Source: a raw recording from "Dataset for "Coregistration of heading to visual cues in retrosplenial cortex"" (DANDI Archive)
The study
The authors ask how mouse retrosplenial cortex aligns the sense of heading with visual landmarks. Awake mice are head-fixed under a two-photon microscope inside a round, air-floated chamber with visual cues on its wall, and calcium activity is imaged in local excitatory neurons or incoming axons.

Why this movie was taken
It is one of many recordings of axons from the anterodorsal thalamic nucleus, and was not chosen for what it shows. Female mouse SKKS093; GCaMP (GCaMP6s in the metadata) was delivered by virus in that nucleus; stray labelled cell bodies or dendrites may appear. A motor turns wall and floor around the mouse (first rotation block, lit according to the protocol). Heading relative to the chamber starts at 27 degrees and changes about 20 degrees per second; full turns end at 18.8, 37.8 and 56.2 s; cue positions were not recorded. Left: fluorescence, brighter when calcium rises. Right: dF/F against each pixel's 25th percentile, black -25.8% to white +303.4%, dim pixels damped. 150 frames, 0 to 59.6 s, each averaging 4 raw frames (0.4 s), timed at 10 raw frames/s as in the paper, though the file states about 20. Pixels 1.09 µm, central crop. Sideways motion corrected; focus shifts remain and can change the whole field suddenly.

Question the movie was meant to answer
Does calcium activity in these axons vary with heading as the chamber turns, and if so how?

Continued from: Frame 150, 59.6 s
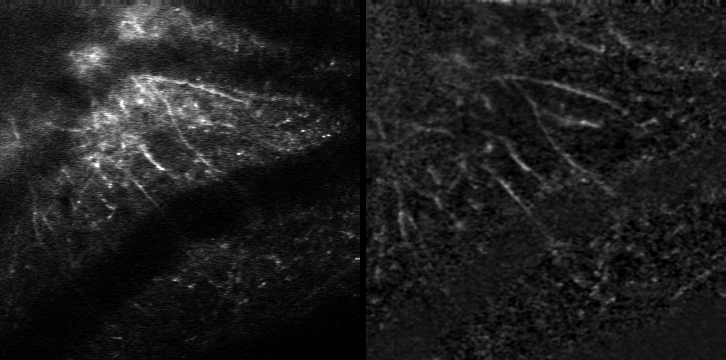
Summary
Anterodorsal thalamic axons bring a heading signal to retrosplenial cortex. Their spikes admit calcium, which GCaMP6s reports with about a second's lag. Here the chamber turned while the head stayed still, so vestibular input could not track the turn.

Signal was never shared evenly across the arbor; it passed between small groups of processes, most rising within about a second and fading with time constants of roughly 1 to 3 s. Several groups fired more than once. One upper neurite lit at 1.6, 8.8, 24.0 and 57.2 s. A vessel-edge neurite, a swollen process and a lower-left one lit together at 21 s and again at 27 s. A thick branched neurite, a curved one and a beaded descending one lit at 19.6 and 38.0 s. Radiating hubs appeared at 28.8 s, near-silence followed at 36.8 s, and a beaded chain beyond the vessel stayed bright from about 43 to 53 s.

Fine puncta and a dark gap held their places, so most exchanges were probably calcium events. Slow drift and small depth changes, notably near 57 s, may have added to them. Many smooth, radiating processes look more like stray dendrites than axons.

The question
Calcium varied strongly, but the movie does not establish heading tuning in these axons. The best support is the 19.6 s set, which rose near 30 to 40 degrees on two successive turns and fell to half strength near 105 to 135. Yet it was dark at that heading when the movie began and again at 57 to 59.6 s.

Other processes argue against a single preferred heading. The upper neurite began responding near 55, 190, 120 and 45 degrees, the vessel-edge set near 67 and 173, and a beaded strand beyond the vessel near 25 and 255. Among several hundred puncta, likely to include most of the true axons, activity matched across turns no more convincingly at equal headings than at shifted ones; with three turns, weak tuning in a minority would be missed.

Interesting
1. A dark oval gap in the arbor at the lower left, perhaps an unlabelled cell body or small vessel, and the puncta around it stay visible from start to end. Because a gap does not fire, it argues against large focus changes, and the speckle shows no once-per-turn cycle. Fairly sure; a calcium-independent red label would test it.

2. The vessel-edge neurite, the swollen process and the lower-left neurite lit together twice, less than 6 s apart. They may be branches of one cell, probably a dendritic tuft, since tuft-wide calcium transients are common in layer 5 cells of visual cortex [PMC6974354]. Moderately sure; tracing them in a z-stack would test it.

3. The beaded chain (43.6 s) stayed bright through well over 150 degrees and later seemed linked to a radiating hub. It could be a broadly active axon or a varicose dendrite. Unsure; tracing it in a stack, with staining for presynaptic and dendritic markers, would decide.

